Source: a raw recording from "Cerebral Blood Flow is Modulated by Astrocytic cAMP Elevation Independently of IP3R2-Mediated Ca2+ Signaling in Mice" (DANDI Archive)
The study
Astrocytes wrap the brain's blood vessels. The authors ask whether raising cAMP in mouse cortical astrocytes changes vessel diameter, and whether this needs calcium release through the IP3 receptor type 2 (IP3R2). A bacterial adenylyl cyclase that makes cAMP under blue light (bPAC) is expressed in astrocytes by AAV.

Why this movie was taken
It is one of many recordings, from IP3R2 wild-type and knockout mice, made to compare responses to bPAC activation; it was not chosen for what it shows. This mouse is wild-type, female, 15 weeks, awake. Somatosensory cortex is seen from above with a one-photon macroscope. Left: fluorescence of Pink Flamindo in astrocytes, brighter when cAMP rises; vessels are dark and single cells are not resolved. Right: smoothed change from the first 18 s (mid-grey none, white brighter, black dimmer; range ±12.1%). Blue light is on from 18.9 to 19.9 s; the even flash then is light leaking into the camera. The clip is an excerpt (raw frames 231-830 of 1600), 0 to 119.2 s, 150 frames 0.8 s apart, each averaging 4 raw frames. Motion and bleaching are not corrected; blood volume, movement and bleaching also change brightness. Scale not recorded.

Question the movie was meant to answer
Does fluorescence over the cortex and its vessels change after the blue-light pulse, and if so where, when, in which direction and for how long?

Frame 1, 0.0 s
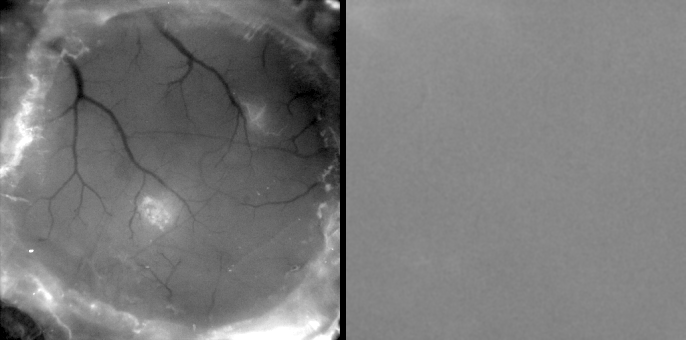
Astrocytes tile this awake mouse's somatosensory cortex, and their endfeet wrap arterioles, capillaries and venules, placing them between neurons and blood supply. In astrocytes generally, noradrenaline and other signals acting through Gs-coupled receptors raise cAMP, and PKA and Epac relay it to metabolism and perhaps to vessel tone; Gq-coupled receptors instead release calcium through IP3R2. Here bPAC bypasses the receptors: blue light will make it convert ATP to cAMP inside astrocytes, until phosphodiesterases break that cAMP down. With IP3R2 intact in this wild-type animal, any calcium step that cAMP recruits remains possible, but Pink Flamindo reports only the cAMP.

The cortex is at rest, before the pulse. Pink Flamindo gives a diffuse glow summed over many unresolved astrocytes, with one brighter, speckled patch beside a branch of a large pial vessel, probably dense expression near an AAV injection, though damaged or autofluorescent tissue could look similar. Branching pial vessels stand out dark because haemoglobin absorbs light and blood carries no sensor. The change map is almost uniformly neutral, including around that patch, so astrocytic cAMP and blood volume sit close to their baseline averages, and dilation or constriction would have to emerge from this state.

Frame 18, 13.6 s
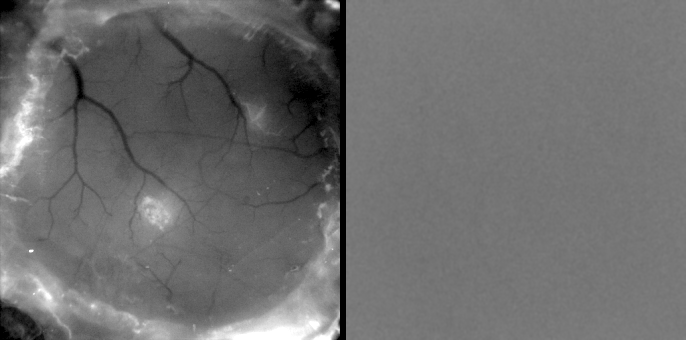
The cortex stays at rest with no sustained change, so astrocytes are probably holding cAMP steady, with basal cyclase activity balanced by phosphodiesterases. Brightness across the whole field only wavers by about one percent, slightly up near 8.8 s and slightly down by 13.6 s, and the densely labelled patch does not depart from its surroundings.

Such a shared, reversing waver is unlikely to be cAMP made by one group of astrocytes. In awake mice, blood volume drifts by itself through vasomotion and shifts in arousal, and more haemoglobin would dim the sensor everywhere; lamp fluctuation could look the same. Faint vessel outlines come and go in the change map, which fits slight changes in calibre or tiny brain movements, but the pial branches show no lasting dilation or constriction. A response to bPAC must therefore exceed this waver or outlast it.

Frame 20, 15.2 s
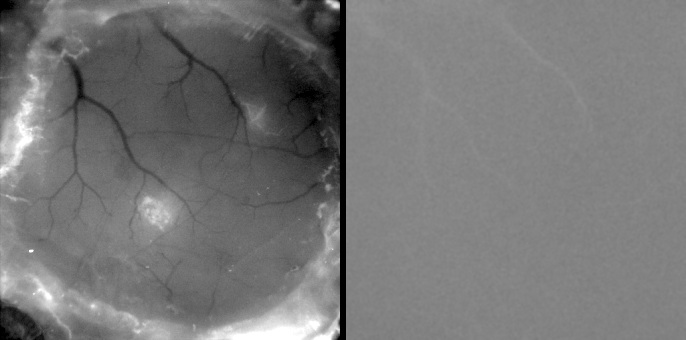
The pial vessels are probably holding slightly less blood for a moment, part of the spontaneous vascular activity of an awake cortex. Over 1.6 s the tissue goes from about 1% below baseline to 0.5% above it. Both large branching pial trees are already paler than the tissue beside them at 14.4 s, by about half a percent, and remain so at 15.2 s, when the upper one is clearest. Less haemoglobin would absorb less light over the vessels.

Lamp drift cannot make the vessels pale against their own surroundings, since it would change both by the same fraction. It could still explain much of the tissue's swing, which the non-cortical rim largely shares. The vessel lines lack an obvious dark partner edge, which argues against a sideways brain shift, though a small focus change could look similar. A cAMP rise is a poor explanation: blue light has not yet driven bPAC, and the densely labelled patch does not stand out. The vessels are therefore already moving before the pulse.

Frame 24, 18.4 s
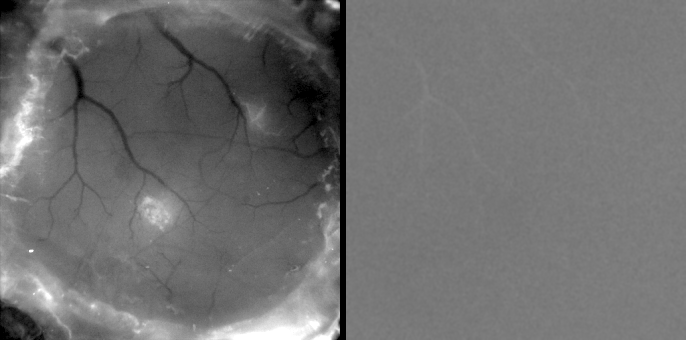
Both pial trees have probably lost a little blood again, while the cortex around them shows no sign of a cAMP rise. The tissue falls back from its small rise to about half a percent below baseline by 16.8 s, when the vessel outlines have almost vanished. They return together at 17.6 s and persist at 18.4 s, somewhat stronger on the left trunk and its fork than on the upper vessel. Across the rest period the two trees pale and darken largely in step, as a shared drive such as arousal, blood pressure or coordinated vasomotion would produce; a slight focus shift could also move them together.

The vessels now brighten while the tissue is slightly dim, and over the whole rest period the two are only loosely linked. A single fall in blood volume therefore does not explain both, and lamp drift could contribute to the field-wide waver, which reaches the non-cortical rim. The densely labelled patch stays unremarkable. No flash is visible yet, so this is still spontaneous activity, before bPAC acts.

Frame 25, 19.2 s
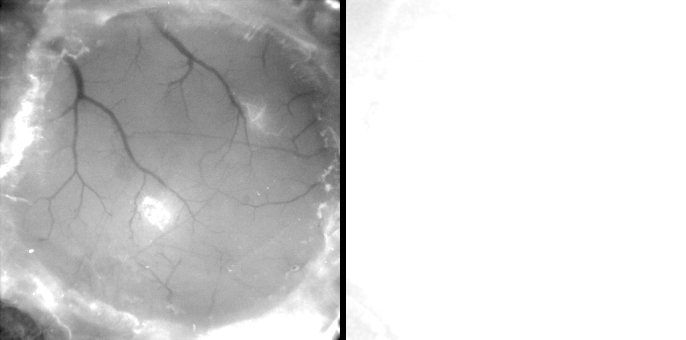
Blue light is now reaching the cortex, so bPAC in the expressing astrocytes should be switching on: its BLUF domain absorbs the light through a flavin and activates the attached cyclase, which turns ATP into cAMP. In other work, bPAC's active state persists for several seconds to tens of seconds after illumination, so synthesis could outlast this one-second pulse.

None of that can be read from Pink Flamindo yet. The whole field jumps within one frame, saturating almost all of the change map, and the sensor-free blood in the pial trunks brightens along with the tissue and the non-cortical rim. That is leaked blue light, not cAMP. The same added light makes the vessels look paler, so their lower contrast is not evidence of constriction; both trees keep their course and roughly their width. The brighter patch is washed out too, so any cAMP rise or vessel response must be judged once the light is off.

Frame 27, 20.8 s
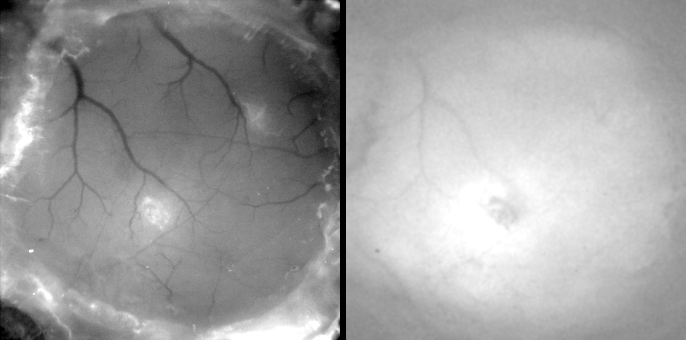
The cortex stays brighter than baseline after the blue light ends, so astrocytes probably already hold more cAMP as bPAC makes it. At 20.8 s the excess averages almost 9% across the exposed cortex, but only 2-5% over the rim. It is strongest, about 12%, in tissue around the densely labelled patch, as expected where bPAC and the sensor are abundant.

The apparent shrinkage from 20.0 to 20.8 s is mostly the end of the light pulse, not cAMP breakdown: the part that disappears has the same spatial pattern as the leaked light at 19.2 s, at about a third of its strength, and is large even over the rim. A brief direct effect of blue light on the mApple-based sensor is possible, but in HeLa cells carrying Pink Flamindo without bPAC, blue light caused little increase [PMC5544736].

The patch core rises by a smaller fraction than its surround, largely because it was brighter to begin with; in absolute terms it gains nearly as much. Some of its glow may therefore be insensitive to cAMP, such as autofluorescence. The left pial tree also gains less than the tissue. Sensor-free blood above brightening tissue, or slight filling with blood, could each explain this; no clear widening shows.

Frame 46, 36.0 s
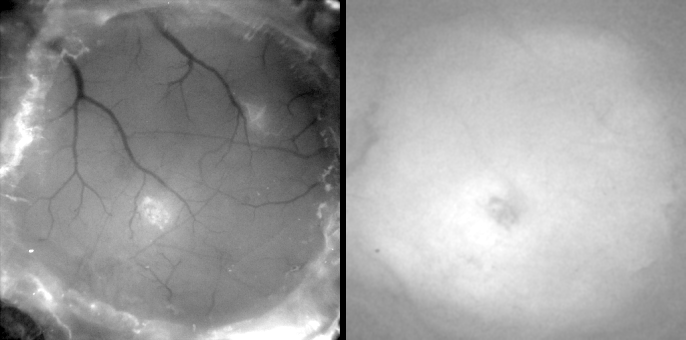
Astrocytes probably still hold raised cAMP 16 s after the pulse. Pink Flamindo stays about 8% above baseline across the cortex and near 12% beside the densely labelled patch, with no clear decline, while the rim stays nearer baseline. In oocytes, bPAC's output after a brief flash decays with a time constant of about 10 s [PMC8522238], so synthesis should now be well down. The flat signal then suggests slow breakdown by phosphodiesterases, or a sensor near its ceiling that hides an early fall. A slow blue-light effect on the sensor remains possible without a bPAC-free control.

Blood probably modulates this plateau. Both pial trees run darker than the tissue for most of it, with tissue dips to about 7.5% at 23.2 and 25.6 s and a recovery to 8.7% between them. The trees turn paler than the tissue at 30.4-32.0 s, as the excess reaches its highest value since the leak ended, nearly 10% at 32.0 s; they darken again at 32.8-35.2 s and nearly blend in by 36.0 s. Sensor-free blood above bright tissue would make vessels look darker on average, but cannot reverse so fast, so blood content or arousal probably changes as well. Vessel widths show no clear change.

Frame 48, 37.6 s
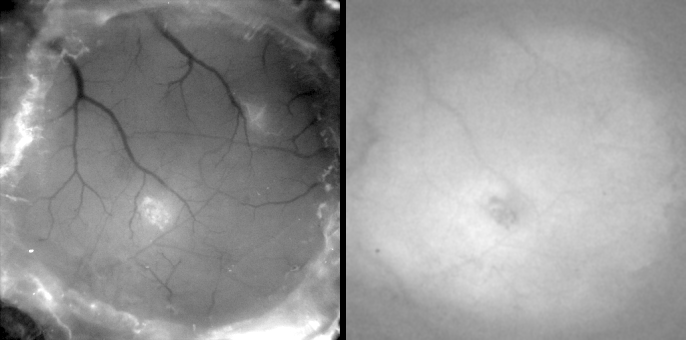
The cortex dims quickly while the pial vessels fill slightly, so a blood or light waver, rather than cAMP clearance alone, probably causes most of this step. Over 1.6 s, Pink Flamindo's excess shrinks across the whole cortex from about 8% to 7%, including around the densely labelled patch, but stays well above baseline. Both pial trees darken a little further than the tissue: the left tree's long branch toward the patch is faint at 36.8 s and distinct by 37.6 s, the upper trunk is weaker, and finer vessels near the patch also emerge.

Extra haemoglobin would absorb light over the vessels and, through smaller unresolved vessels, in the tissue too. Yet the vessels were darker still at 34.4-35.2 s while the tissue was brighter, so pial blood does not account for the whole loss. The rim dims too, which favours a field-wide component, and a small start to cAMP clearance may underlie it. Phosphodiesterases alone would not readily explain so fast a drop or the added darkening along vessels. The vessel lines lack an obvious bright partner edge, which argues against a sideways shift. Astrocytic cAMP itself probably remains raised.

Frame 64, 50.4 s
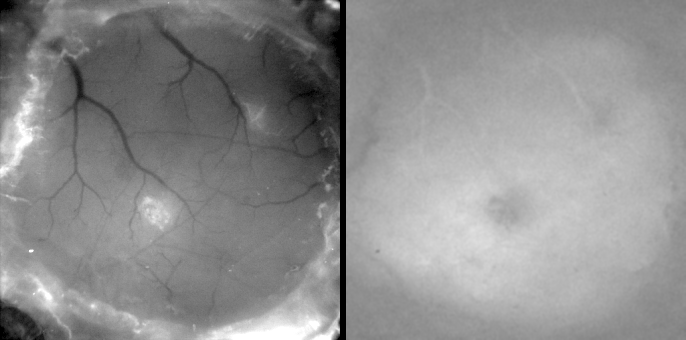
Astrocytic cAMP probably remains raised 30 s after the pulse but has begun to fall as phosphodiesterases clear what bPAC made; from its 10 s decay in oocytes [PMC8522238], little bPAC activity should remain. First, Pink Flamindo's excess wavers between about 7 and 8% at 38.4-44.0 s while the pial vessels blend into the tissue. From 44.0 s it falls steadily, from near 8% to about 5% at 50.4 s. By then it is only about 3% in cortex around and between the upper stretches of the pial trees, while tissue around the densely labelled patch stays near 8%.

This decline differs from the earlier dips: both pial trees turn paler than the tissue at 48.0-50.4 s, so more pial blood does not readily explain it. The trees may hold less blood, but their widths change by no more than a few percent. A focus shift is a weak alternative because fine texture in the patch and rim is not blurred further, although rim streaks and a slight brain shift at 48.0 s point to a brief movement. Bleaching could add to the fall, so neither its full cause nor constriction is established yet.

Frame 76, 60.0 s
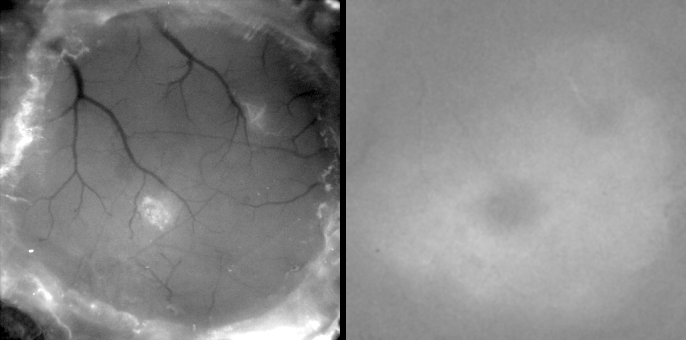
Astrocytic cAMP is probably falling as phosphodiesterases clear it, though it still seems raised near the densely labelled patch 40 s after the pulse. Blood-volume swings ride on this decline. At 52.0 s the tissue brightens as both pial trees turn distinctly pale, fitting less blood. At 53.6 s tissue and vessels darken together, fitting refilling, and both partly rebound at 55.2 s.

The slower loss outlasts these swings: at 60.0 s the trees are no darker than at 53.6 s, yet Pink Flamindo's excess has fallen from nearly 5% to about 4%, and the fall runs at a nearly steady pace. Pial blood therefore does not readily explain it, but bleaching might contribute. By 60.0 s the vessels nearly blend in, and the cortex around the left tree is about 2% above baseline.

The lagging zone now spreads beyond the patch core, and the core's excess has fallen further below that of the surrounding ring than it was during the plateau. A fixed autofluorescent share would keep the ratio constant, and a saturated sensor would narrow the gap as cAMP falls. Faster decay of the signal in this zone, perhaps through faster clearance or less bPAC, therefore fits better.

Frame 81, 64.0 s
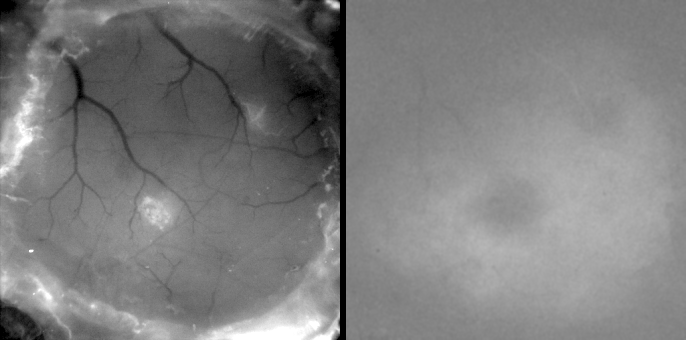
The pial vessels probably lose a little blood briefly and then refill, while astrocytic cAMP, still modestly raised, keeps falling underneath. After a dimming at 60.8 s, both trees turn pale along their trunks and branches at 61.6 s; the tissue brightens by 62.4 s to about its 60.0 s level. The paleness fades at 63.2 s, and by 64.0 s the tissue dims again and the left tree is slightly darker than its surroundings while the upper trunk stays faintly pale. At 60.0 and 64.0 s the vessels are in nearly the same state, yet the cortex has gone from about 4% to under 3% above baseline, continuing the steady fall seen since 44 s.

Vessels leading tissue by about a frame fits a change in pial vessels followed by less blood downstream, though this movie cannot tell arterioles from venules. Neither tree is lastingly wider or narrower.

The densely labelled patch core is still about 1.6% above baseline, lower than the ring around it but higher than the cortex around the left tree. A smaller zone by the bright structure at the upper vessel's end also lags its neighbours. Lag at bright sites could come from a larger cAMP-insensitive glow, but quicker signal loss in the patch is at least as likely.

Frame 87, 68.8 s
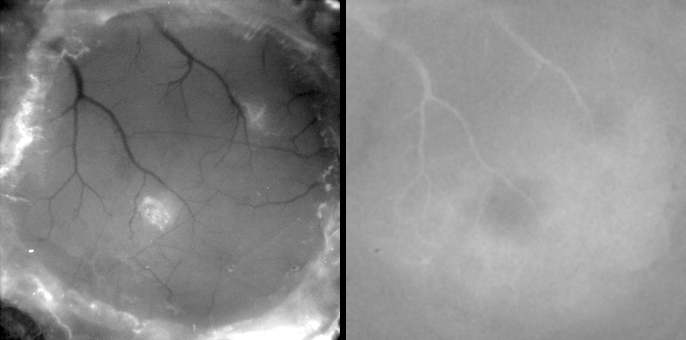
The two pial trees briefly shade the cortex less, so they probably hold less light-absorbing blood. From 64.8 to 68.0 s they stay slightly paler than the tissue, the left trunk increasingly so. At 68.8 s the paleness jumps on both trees and reaches the finer branches, including the left tree's long branch past the densely labelled patch, as the cortex brightens by about 2%. The vessels' dark shading is then several percent weaker than just before, but their widths do not measurably change, so constriction is possible rather than shown. A fainter vessel running in from the opposite rim hardly changes, but it follows the others only weakly even at other times, so this says little about which vessels are arterioles.

The sudden tissue gain is unlikely to be new cAMP: it is too quick, about 49 s after the pulse, and the rim shares it. Such a joint step in vessels, tissue and rim fits a movement or arousal event in the awake mouse, with a change in blood pressure, blood volume or lighting. Fine texture in the patch stays sharp, so a large focus shift is unlikely. A delayed bPAC effect cannot be excluded. Pink Flamindo's excess remains around the patch, whose core still lags, so cAMP is probably still modestly raised.

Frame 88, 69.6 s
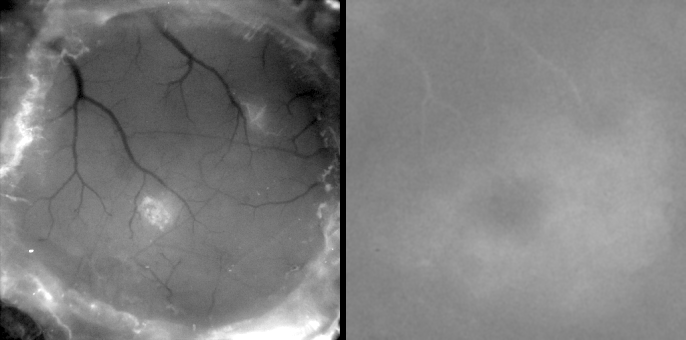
The pial trees are probably refilling with blood, which puts more light-absorbing haemoglobin back over and within the cortex. Within 0.8 s the paleness disappears from the finer branches, including most of the left tree's long branch toward the densely labelled patch, and persists only faintly along both trunks. The tissue dims with them across the field and over the rim, so the cortex around the left tree returns close to baseline.

So quick a rise and reversal is not specific to smooth muscle. Arterioles can change tone within about a second, but a body movement that briefly alters blood pressure, lighting or focus would fit the abrupt step at least as well.

Phosphodiesterases are unlikely to clear cAMP this fast. Pink Flamindo's excess remains around the patch, with its core still lagging, so astrocytic cAMP there is probably still modestly raised 50 s after the pulse.

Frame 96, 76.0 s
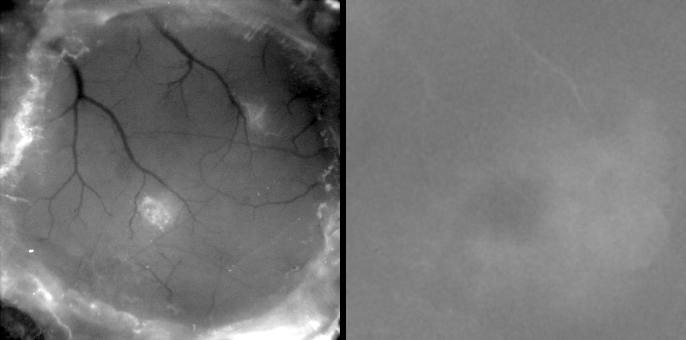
Astrocytic cAMP is probably still drifting back toward rest as phosphodiesterases clear it, 56 s after the pulse, when little bPAC activity should remain. By 76.0 s Pink Flamindo's excess is weaker and confined mainly to cortex between the densely labelled patch and the opposite rim, where it is about 2%, while tissue around the left tree is nearly 1% below baseline. The patch core is below baseline by about the same amount, and so is part of the rim. Since cAMP below its resting level would be unexpected after bPAC activation, a slow dimming of the field, probably bleaching, is likely to contribute; it does not single out the bright site.

Pial blood does not readily explain the loss: both trees turn pale at 72.0 s, nearly vanish at 73.6 s and are just as pale again at 75.2 s, yet the tissue is about 1% dimmer than at 72.0 s. These reversals fit vascular fluctuation, but at 72.8 s the left tree's long branch gains a dark partner edge and the brain shifts slightly, so movement contributes to at least that change. By 76.0 s paleness persists mainly on the upper trunk, and no lasting change in vessel width is evident.

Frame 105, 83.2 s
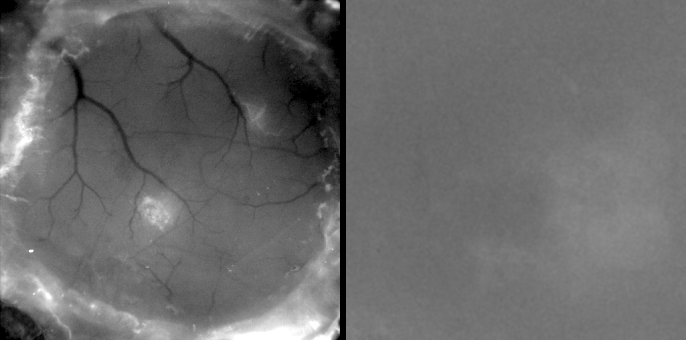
Astrocytic cAMP has probably returned close to rest over much of the cortex 63 s after the pulse, leaving a residue mainly between the densely labelled patch and the opposite rim. Pink Flamindo's excess contracts toward that area by 83.2 s. On the left tree's side, the cortex is now between 1 and 2% below baseline and the patch core no longer stands out from it.

Phosphodiesterases returning cAMP to rest would not readily carry the signal below it. The rim has dropped by nearly as much, so bleaching or another field-wide loss probably adds to the fall. The last dimming, after 81.6 s, is field-wide and fast, more like the blood or lamp waver seen before the pulse than cAMP clearance. Both pial trees pale at 76.8-78.4 s, fade by 80.8 s, return faintly at 81.6 s and blend in by 83.2 s.

The residue's offset from the patch separates the size of the response from its duration. The rise was largest around the patch, yet it lasts longest toward the opposite rim, on the side where the leaked blue light was brightest. A larger light dose there, and so longer or greater cAMP synthesis, is a plausible cause; locally slower breakdown would look the same.

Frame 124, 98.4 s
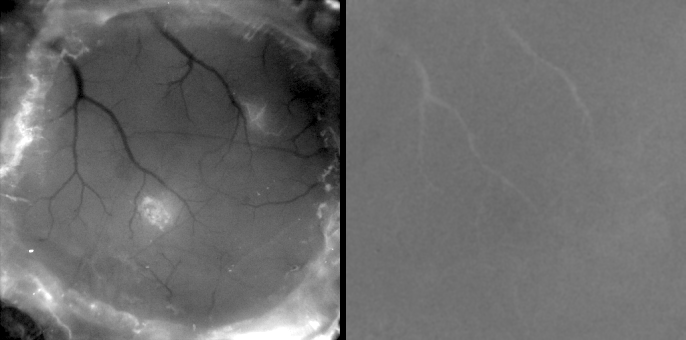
Astrocytic cAMP has probably returned close to rest across the imaged cortex by about 78 s after the pulse, as phosphodiesterases clear what bPAC made. Pink Flamindo's remaining excess, between the densely labelled patch and the opposite rim, fades gradually through 91.2 s and is barely distinguishable by 95.2-98.4 s. It fades across episodes of both pale and blended vessels, so blood swings do not readily explain the loss. Bleaching may hide a small residue, since the whole field, rim included, now sits about 1-2% below baseline, the patch core no more than its surround.

The pial trees continue to fluctuate: both are pale at 85.6-89.6 s, nearly vanish at 91.2-92.0 s, are pale at 93.6 s, vanish at 95.2 s and are pale again at 98.4 s. That is one cycle every 4-5 s, faster than the roughly 0.1 Hz usually described for spontaneous vasomotion [PMC11023696], so arousal, breathing-related changes or movement may drive part of it. The vessels now swing mostly between baseline and paler, rarely darker, so they shade the cortex slightly less on average; their widths stay within a few percent of baseline, which does not establish constriction. Because these swings outlast the sensor response, they do not simply track astrocytic cAMP.

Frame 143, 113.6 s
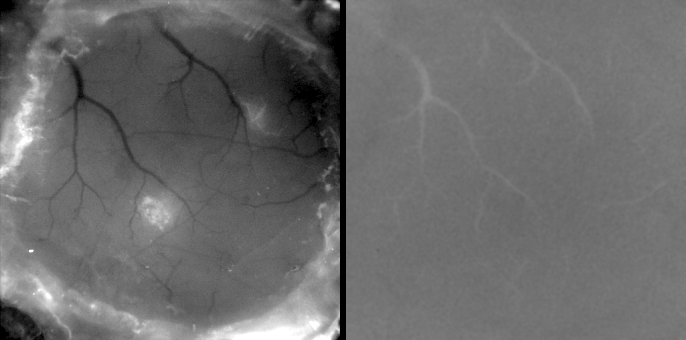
The cortex has probably settled into its resting blood rhythm, with astrocytic cAMP near baseline 94 s after the pulse. No regional Pink Flamindo excess re-emerges: the area between the densely labelled patch and the opposite rim, where the residue lasted longest, now rises and falls with its surroundings.

What remains looks largely vascular, with some field-wide drift. Both pial trees are pale until about 100 s, nearly vanish at 101.6 s and are strongly pale again at 103.2-104.0 s. They almost disappear once more at 107.2-108.8 s as the whole cortex dips to about 2.5% below baseline, fitting refilling with light-absorbing blood. By 113.6 s the trees and their finer branches are pale again and the tissue partly recovers, fitting less blood. Cortex around the patch and the rim alike stay 1-2% below baseline, consistent with some bleaching.

The vessel from the opposite rim also pales at 113.6 s, so the fluctuation is not confined to the two trees; wider blood-volume or focus changes contribute. The repeated near-complete returns show that the paleness is not a fixed constriction, although the vessels are paler than at baseline on average.

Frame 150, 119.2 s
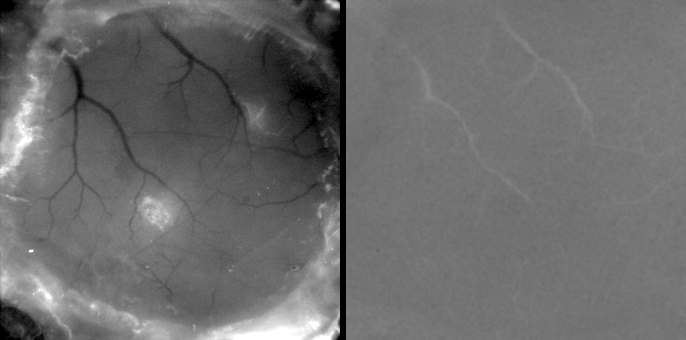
The cortex ends the clip with its vessels still fluctuating and no visible cAMP response, so astrocytic cAMP is probably near rest 99 s after the pulse. Pink Flamindo brightens briefly at 114.4 s, by about 1.4% and most toward the rim beyond the upper vessel, then falls back within 0.8 s. That is too brief for phosphodiesterase clearance, and nothing rises selectively around the densely labelled patch.

Both pial trees nearly vanish at 115.2 s as the tissue dims, fitting refilling with blood, then pale again by 116.8 s and reach their palest of the whole clip at 117.6-118.4 s, fitting less blood. Their widths still do not clearly change. By 119.2 s the left tree's descending branch has nearly blended in while its long branch and the upper trunk stay pale. Branch-by-branch tone could do this, but so could a small brain shift, which affects vessels differently according to their direction.

Overall, the sensor's rise held a plateau until about 35 s, with its highest value at 32.0 s, fell by half by about 60 s, 40 s after the pulse, and was gone by 80 s over the cortex as a whole. On average the vessels ran darker than the tissue during the plateau and paler after it, with fast swings throughout, so this recording alone shows no clear cAMP-driven dilation or constriction.

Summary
Astrocytes tile this cortex and wrap its vessels; when activated, bPAC makes cAMP in them and phosphodiesterases break it down. Before the pulse the resting cortex wavers by about one percent, and the pial trees already pale and darken together, through vascular fluctuation with some movement. The flash at 19.2 s is leaked light, and most of what disappears by 20.8 s is its tail. From 20.8 s Pink Flamindo stays about 8% above baseline across the cortex and about 12% beside the densely labelled patch, consistent with raised astrocytic cAMP. This plateau lasts until about 35 s, with brief dips at 23.2 and 25.6 s and its highest value at 32.0 s. A steady fall from about 44 s halves the excess by about 60 s, as expected if phosphodiesterases clear cAMP after bPAC's activity has faded. By 76.0 s the excess lies mainly between the patch and the opposite rim, and by 95.2-98.4 s it is barely distinguishable. The whole field, rim included, then sits 1-2% below baseline, probably through bleaching. The pial trees keep fluctuating to 119.2 s.

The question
Yes for the cortex; only partly for the vessels. Fluorescence rises after the pulse across the cortex, by about 8%, holds until about 35 s, is halved by about 60 s and averages baseline by about 80 s, lasting some 10-15 s longer toward the opposite rim. The patch core rises by a smaller fraction and falls sooner. Another recording from this mouse, and recordings from two other wild-type mice and one IP3R2 knockout, show a similar plateau and return, so the sensor response does not appear to need IP3R2. No bPAC-free control was available; blue light alone did little to Pink Flamindo in HeLa cells [PMC5544736], so cAMP is the likely but unproven cause. Over the vessels, fast swings go both ways before and after the pulse. On average they are darker than the tissue from 20.8 s to about 44 s and paler late on. Sensor-free blood above brighter tissue could cause much of the first, and vessel widths stay within about 5% of baseline, so neither dilation nor constriction is established.

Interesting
1. The excess lasts longest toward the opposite rim (76.0 s), although it was largest around the patch. Decay is slower where the leaked blue light was brighter, so a larger light dose may prolong synthesis; both simply grade across the cortex, so slower local breakdown remains possible. The pattern is clear, the cause uncertain. Varying light dose and position, mapping bPAC and inhibiting phosphodiesterases would test this.

2. The patch core rises by a smaller fraction than its surround and falls faster (60.0 s). Its absolute gain is nearly as large, so extra cAMP-insensitive glow explains part of the lag, but not the faster fall. Bleaching is a poor explanation because the core ends no lower than its surround in fractional terms, and sensor saturation would narrow the gap with time. Less bPAC or faster clearance is possible. Histology, forskolin calibration and sensor-free tissue could separate these.

3. The pial trees drift from darker to paler than the tissue as the sensor excess fades, and are palest at 117.6-118.4 s. The other recordings share the early darkening; the late paling is clear in only some, including the knockout. Sensor-free blood, slight dilation followed by less blood, arousal or focus drift could contribute. My confidence in constriction is low. Motion-corrected diameter measurements by two-photon imaging, pupil and movement tracking, and light-only controls would test it.

